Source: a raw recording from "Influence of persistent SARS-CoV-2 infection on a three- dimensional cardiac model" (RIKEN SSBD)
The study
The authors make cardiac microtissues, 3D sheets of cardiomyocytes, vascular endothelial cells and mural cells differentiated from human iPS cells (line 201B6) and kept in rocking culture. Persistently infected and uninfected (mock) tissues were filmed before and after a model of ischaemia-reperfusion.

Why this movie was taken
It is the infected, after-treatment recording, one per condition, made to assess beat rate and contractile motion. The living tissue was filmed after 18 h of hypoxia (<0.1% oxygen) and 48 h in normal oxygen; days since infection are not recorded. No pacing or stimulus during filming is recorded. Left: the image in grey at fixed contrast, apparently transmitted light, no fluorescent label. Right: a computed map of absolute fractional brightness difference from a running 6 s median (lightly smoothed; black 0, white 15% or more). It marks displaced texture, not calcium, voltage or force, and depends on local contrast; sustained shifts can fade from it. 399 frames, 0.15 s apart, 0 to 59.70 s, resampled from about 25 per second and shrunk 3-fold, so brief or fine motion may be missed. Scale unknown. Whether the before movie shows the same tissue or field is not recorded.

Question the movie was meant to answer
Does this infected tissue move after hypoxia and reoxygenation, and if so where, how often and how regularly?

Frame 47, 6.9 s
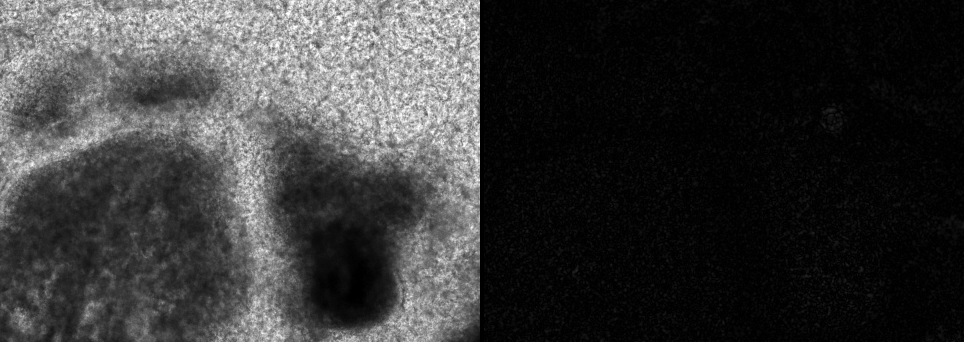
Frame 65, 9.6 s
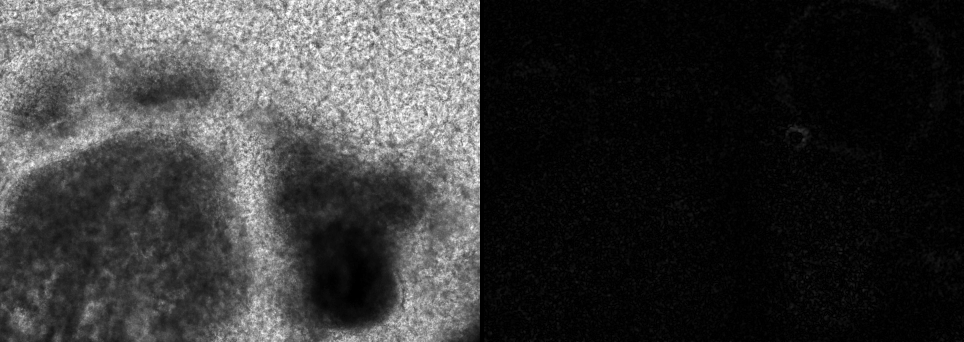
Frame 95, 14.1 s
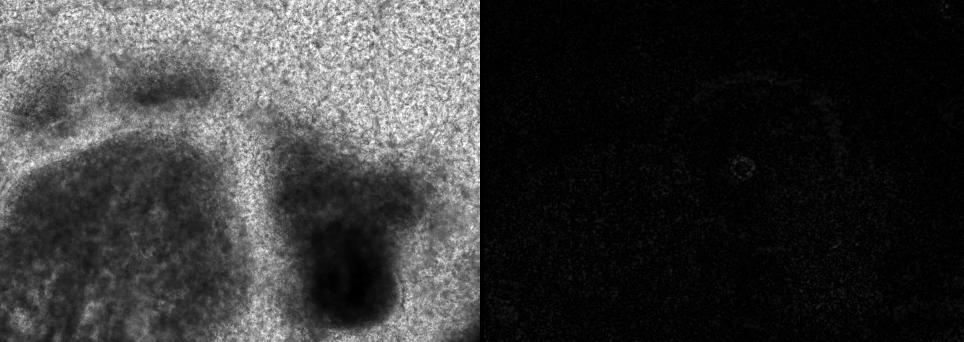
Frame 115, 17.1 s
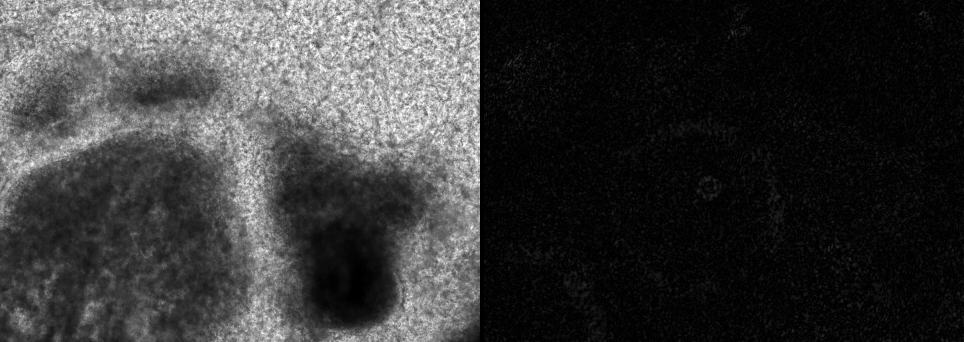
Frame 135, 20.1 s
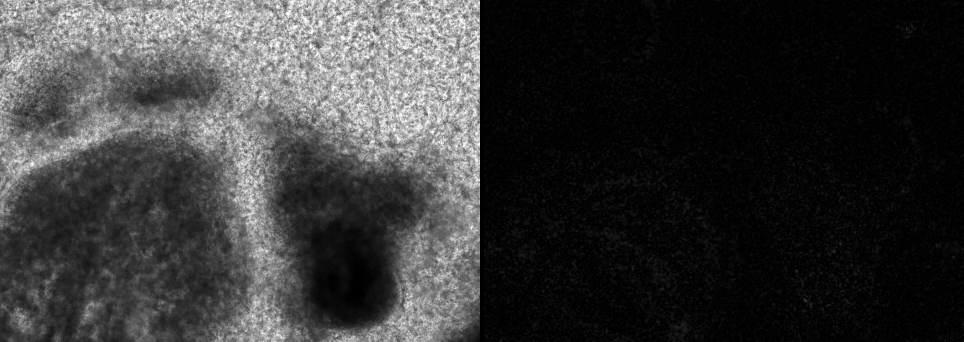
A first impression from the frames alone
A remote region moves about 0.6 s after each beat, when the main tissue is almost at rest. At 27.2 s (frame 182) this corner carries most of the motion signal while the patches and lobe are already quiet. The notes report the same late shift after earlier beats. The delay is far longer than the 0.15 s between the knot side and the outermost patch, and it outlasts most visible relaxation. A simple pull should peak with the main twitch. It could be a second piece of muscle outside the field, driven 1:1 through slow or damaged coupling. It could also be delayed fluid or film recoil, or one piece tugging another as it relaxes. If it is muscle, it would show a strongly delayed but reliably captured region, which matters for re-entry risk in infected, reoxygenated tissue.

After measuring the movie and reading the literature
Late second twitch pulls one corner each beat
About 0.6 seconds after each of the 12 beats filmed in one infected heart tissue, when the main twitch is almost over, one corner of the view is briefly tugged towards a point just outside the picture, possibly by a separate piece of muscle that follows each beat late.

In one infected, reoxygenated cardiac sheet, one corner moves late after 12 of 12 beats. That is firm. That muscle outside the picture causes it is an inference that could not be tested here: there is no voltage, calcium or wider view, and the other movies proved poor controls.

What is seen. The corner brightens to 18-23 units about 0.6 s after each beat, against 5-8 in the beat itself, and 0 of 291 other frames pass 5.5. Tracking the grey image, the corner goes down 0.07 pixel in the beat, up 0.24 pixel at 0.60 s, and is nearly back by 0.9 s. Quiet frames scatter by 0.005 pixel. The delay is 0.600 +/- 0.023 s, with slope -0.007 +/- 0.029 s per second of preceding interval. The gap to the next beat varies by 0.55 s. In 12 of 12 beats the two sides of the region lean inwards, as if pulled to a point above the frame, whose distance is uncertain (8-97 pixels).

Could processing have made it? The map's running median cannot, because the raw grey image shows the reversal. Averaging cannot, because every beat shows it singly. Resampling can blur the delay by some 0.02 s but not create a local reversal. Compression might hold back sub-pixel motion, but should not reverse it in one corner; this was not checked in the original file.

What it means. I put 65% on a separate contractile piece that follows each beat late. The pull is opposite to, and three times, the corner's main motion, and an oscillator driven by any single main-tissue trace explains at most 45% of it. Against this, an oscillator with four freely weighted traces reaches R2 0.85, and 0.96 with instantaneous terms, using large cancelling weights. A passive rebound or snapping flap is therefore still possible. A small opposite shift of the whole field is also unexplained. The trigger, electrical or stretch, is untested, and re-entry is speculation.

Other movies. No clear repeat, but in infected-before an inserted event at 0.60 s was missed, mock-before has two or three usable beats with mixed results, and mock-after moves everywhere. Nothing can be said about infection or low oxygen.

Literature. The parts read of the source paper (PMC10829886) give rate and a contraction index, not regional delay. Nearest is PMC5929561: a 102 ms step delay across a fibroblast bridge. What would be new is only the length and steadiness of the delay, in one tissue.

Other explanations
1. Passive elastic or fluid recoil (about 0.18). For: fixed delay; flexible multi-input oscillator fits reach R2 0.85-0.96. Against: single-input fits at most 0.45; sign reversal with gain of about 3; inward lean in 12/12 beats.
2. Passive flap or fold outside the field snapping back as the main tissue relaxes (about 0.12). For: off-frame, follows relaxation. Against: near-identical size (0.20-0.26 px) and timing over 12 beats. Cannot be excluded without a wider view.
3. Drifting debris or bubbles (<0.02): rings cross the field, but the corner texture itself shifts and returns, and 0 of 291 other frames reach the level.
4. Stage shift, codec, resampling or motion-map artefact (about 0.03): see full report. A small opposite field-wide shift of about 0.02-0.03 px does accompany the event and is unexplained.
5. Independent uncoupled pacemaker (<0.01): 12/12 lock while intervals vary 4.4-6.3 s.
6. Off-frame piece leading the next beat (<0.01): late-to-next SD 0.55 s against 0.023 s.
7. Infection- or hypoxia-specific: cannot tell, n=1 per condition, controls uninformative.

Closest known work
Nearest, PMC5929561 (opened, passages): fused cardiac spheroids. Action potentials cross a fibroblast spheroid with a step delay of 102+/-27 ms against 5.9 ms through myocytes; conduction failed in 9 of 35. Same: two muscle parts in series, a step delay, usually 1:1. Differs: voltage mapped, stimulated, uninfected. Left as new, if the muscle reading is right: a mechanical delay about six times longer, stable over 12 spontaneous slow beats.
PMC3123623 (opened, passages): myocytes joined by one or two fibroblasts, delays about 1-2 ms and 11 ms; mentions stretch coupling as a possible synchroniser.
PMC8313529 (not opened, abstract): mechanical communication between cardiac spheroids; bears on the stretch option; delay unknown.
PMC10829886 (opened): source of the movie; rate and PIPM only.
PMC9994677, PMC8610601 (not opened, search listing): spike-mediated fusion in iPSC cardiomyocytes and arrhythmia risk; no delayed region in the part seen.

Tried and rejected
Rejected: debris, stage shift and motion-map artefact; interval-dependent delay over the range sampled; event as lead-in to the next beat.
Tried and came out against or weak: passive-oscillator model was not excluded when several inputs were weighted freely; the exact meeting point moves with analysis settings, so the earlier 45-75 px estimate is widened to 8-97 px; spike-in showed that the other movies are poor negative controls.
Not pursued: a small spot at the top edge (x about 255) peaking in the main-twitch tail. Mock-after double bumps are field-wide, not an isolated corner.

